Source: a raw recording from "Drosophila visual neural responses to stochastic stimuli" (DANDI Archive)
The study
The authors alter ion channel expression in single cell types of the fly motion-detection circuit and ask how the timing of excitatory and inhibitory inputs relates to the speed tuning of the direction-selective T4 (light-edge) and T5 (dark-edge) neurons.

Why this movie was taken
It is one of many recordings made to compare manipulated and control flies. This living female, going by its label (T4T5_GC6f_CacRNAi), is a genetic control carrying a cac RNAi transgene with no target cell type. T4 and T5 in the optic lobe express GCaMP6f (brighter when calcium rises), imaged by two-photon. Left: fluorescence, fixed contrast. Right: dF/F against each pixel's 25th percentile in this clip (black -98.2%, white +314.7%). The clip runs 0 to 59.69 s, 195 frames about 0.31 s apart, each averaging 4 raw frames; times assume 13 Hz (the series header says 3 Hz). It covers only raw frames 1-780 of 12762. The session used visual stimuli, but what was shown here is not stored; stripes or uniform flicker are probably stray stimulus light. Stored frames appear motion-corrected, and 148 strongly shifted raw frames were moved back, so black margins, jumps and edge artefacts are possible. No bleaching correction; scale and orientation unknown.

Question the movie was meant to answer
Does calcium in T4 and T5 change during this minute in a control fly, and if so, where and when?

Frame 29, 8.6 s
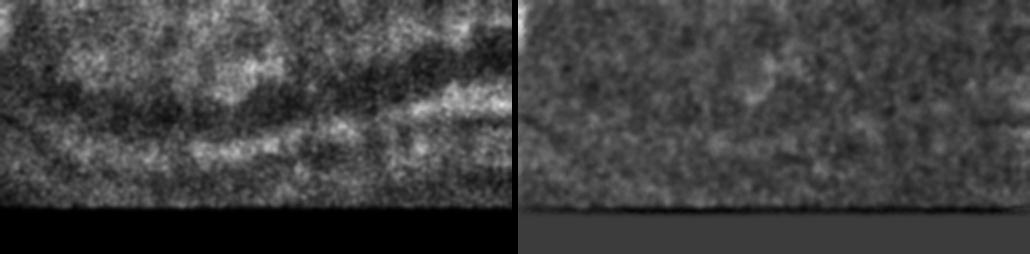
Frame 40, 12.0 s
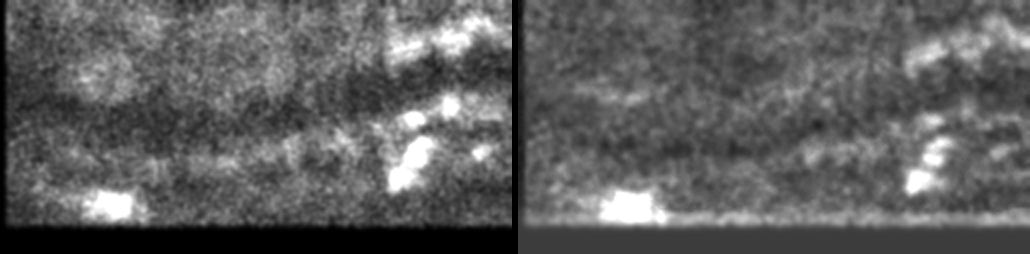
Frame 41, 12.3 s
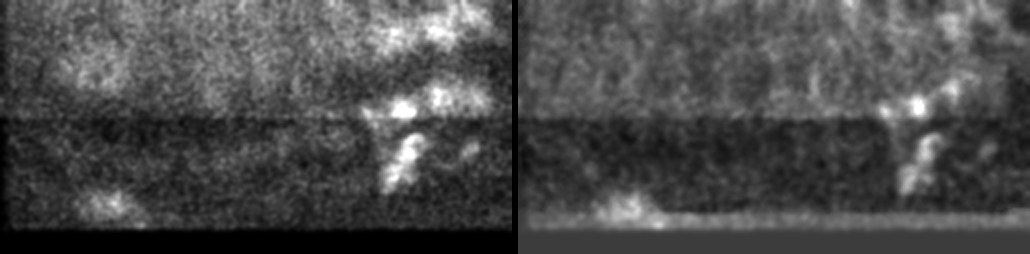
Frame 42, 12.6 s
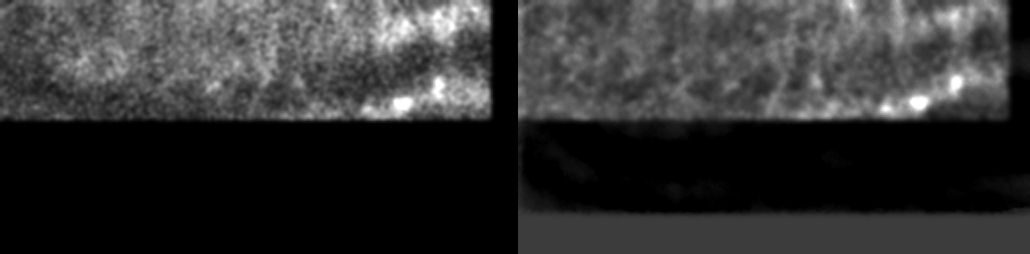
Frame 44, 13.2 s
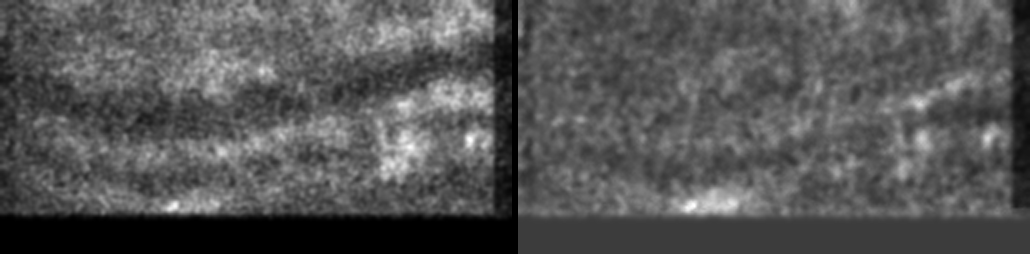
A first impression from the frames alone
Activity steps along the map in opposite orders on successive brightenings. Seen: after the first brightening, activity goes from the central border (8.6-10.2 s) to the lateral edge (11.1 s on), then sweeps along the outer margin. The third brightening begins with the same order (57.8 s centre, 59.7 s lateral edge), about 49 s later. The second is different: activity starts beyond the curved layer near its bright end (33.8-36.0 s), then moves to the neighbouring, more central column (37.5 s) and its neighbour farther from the bright end. Established: T4 and T5 are retinotopic and direction-selective. Inference: bright edges may alternate in direction, with a full cycle of two brightenings, so the repeat interval for a given neurite would be about 49 s rather than about 25 s. Different random stimuli on each presentation could also explain the difference.

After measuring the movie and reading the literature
Fly motion cells reveal a back-and-forth edge stimulus
In six living flies, activity crossed the brain's visual map one way and about 24 seconds later the other way, as expected if light and dark edges were moved back and forth across the screen in a cycle of about 48 seconds.

The decisive test, comparison with a stimulus log, cannot be run, and the block-by-block latency test does not reach significance in this fly alone (rho -0.61, 65 blocks, p 0.25). The case rests on the order of named sites here and on consistency across five other flies.

T4 and T5 neurons tile a map of visual space, so an edge crossing the screen should light their neurites in spatial order, and an edge moving back should reverse it. After re-registration, the central border peaks at 9.8 s and the right column at 12.0 s. On the next brightening the right column comes first, at 33.8-36.0 s, and the central spot and border follow from 37.5 s. The third restarts the first pattern, centre at 58.5 s and left edge at 59.7 s, before the clip ends. The central trace matches its earlier copy at 48.9 s, r 0.98.

Each of the five other flies shows four sweeps in the first 50 s: two one way, about 12 s apart, then two the other way. All ten same-half pairs correlate positively and all eighteen measurable opposite-half pairs negatively. Individually many pairs do not beat a conservative spatial-shift null (5 of 10 and 5 of 18 at p<0.05), and at a stricter threshold one of sixteen opposite pairs turns positive; the sign is otherwise constant. In the one fly where a fifth sweep could be compared, it repeats the first after 48.0 s (rho 0.85).

In all six movies dim regions brighten at about 10-11 s, darken at 23-27 s, brighten at 33-35 s and darken at 47-51 s. I infer a light edge, a dark edge in the same direction, then both in the opposite direction. The first reader's 'bright edges alternate in direction, cycle about 49 s' is therefore supported. What it missed is the dark-edge sweep between brightenings, weak in this fly but clear in others. Random stimuli do not fit the shared timing.

The outer margin answers only the first direction (1.74 against at most 0.10), as a direction-selective population should, but on one reverse sweep.

Could processing have produced it? Brain movement and half-black frames produce false stripes in this movie, but the sites are visible in intact fluorescence frames, and four of the other movies had no frames moved back. Averaging over 0.31 s cannot make 2-4 s differences.

None of this is new biology. The source paper could not be opened. Opened papers describe ON and OFF edges used to pick T4 and T5 ROIs, and retinotopy with direction selectivity is established. The practical value: for these six recordings, repeats should be folded at about 48 s, not 24 s.

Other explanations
1) Different random stimuli on each presentation. Against: the same background steps in 6 of 6 subjects, the same reversal rule in 5 of 5 others, and the third brightening copies the start of the first. About 0.03.
2) Motion, projection or averaging artefact. For: many shifted and half-lost frames in this fly. Against: sites are bright in intact fluorescence frames, survive re-registration, and the pattern is clearer in other movies, four of which had no frames moved back. About 0.02.
3) Spontaneous travelling activity. Against: timing is locked to recording start in six animals. Below 0.01.
4) Wide bars, or stationary flashes at successive positions, instead of edges. Against: background stays high for about 12-17 s after each rise and low for about 7-12 s after each fall, which fits edges leaving the screen bright or dark. Stepped presentation cannot be excluded at 0.31 s sampling. About 0.1, compatible with the reversal.
5) The background steps are calcium or wide-field signal rather than stray light. Not resolved; it does not affect the reversal, only the certainty of polarity.

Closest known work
Nearest: PMC8769539 (opened): GCaMP6f in T4/T5 terminals, ON and OFF edges in several directions for ROI selection, retinotopic tuning maps. Same principle; it maps tuning rather than raw activation order. What is left as new is only the inferred order and timing of the stimulus in these files, not biology.
PMC13211874 (opened): T4/T5 recordings always began with ON and OFF edges in four directions; here only two opposite directions are evident in the first minute.
PMC5582866 (opened): columnar, retinotopic optic lobe; high direction selectivity of T4/T5 layers to ON and OFF edges.
PMC10522332 (opened): ROIs called T4 or T5 from light versus dark edges; no activation-order map in the passages read.
PMC5047565 (opened): topographic maps of T4/T5 terminals to gratings; no temporal reversal in the passages read.

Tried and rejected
A first registration with a smaller search range hit its limits and was redone. The whole-frame lag autocorrelation was dominated by background in other3, so per-block latency maps were used. The spatial-shift null does not make the main fly's latency correlation significant. The main fly's dark-edge windows (28 and 22 blocks; sweeps 2 versus 4 rho -0.44, 17 blocks) had too few null shifts to test. The left edge was not used to judge absence in the second sweep, as 11 of 29 frames there are lost. Not possible here: folding the remaining raw frames at 24 and 48 s, and comparison with a stimulus log.

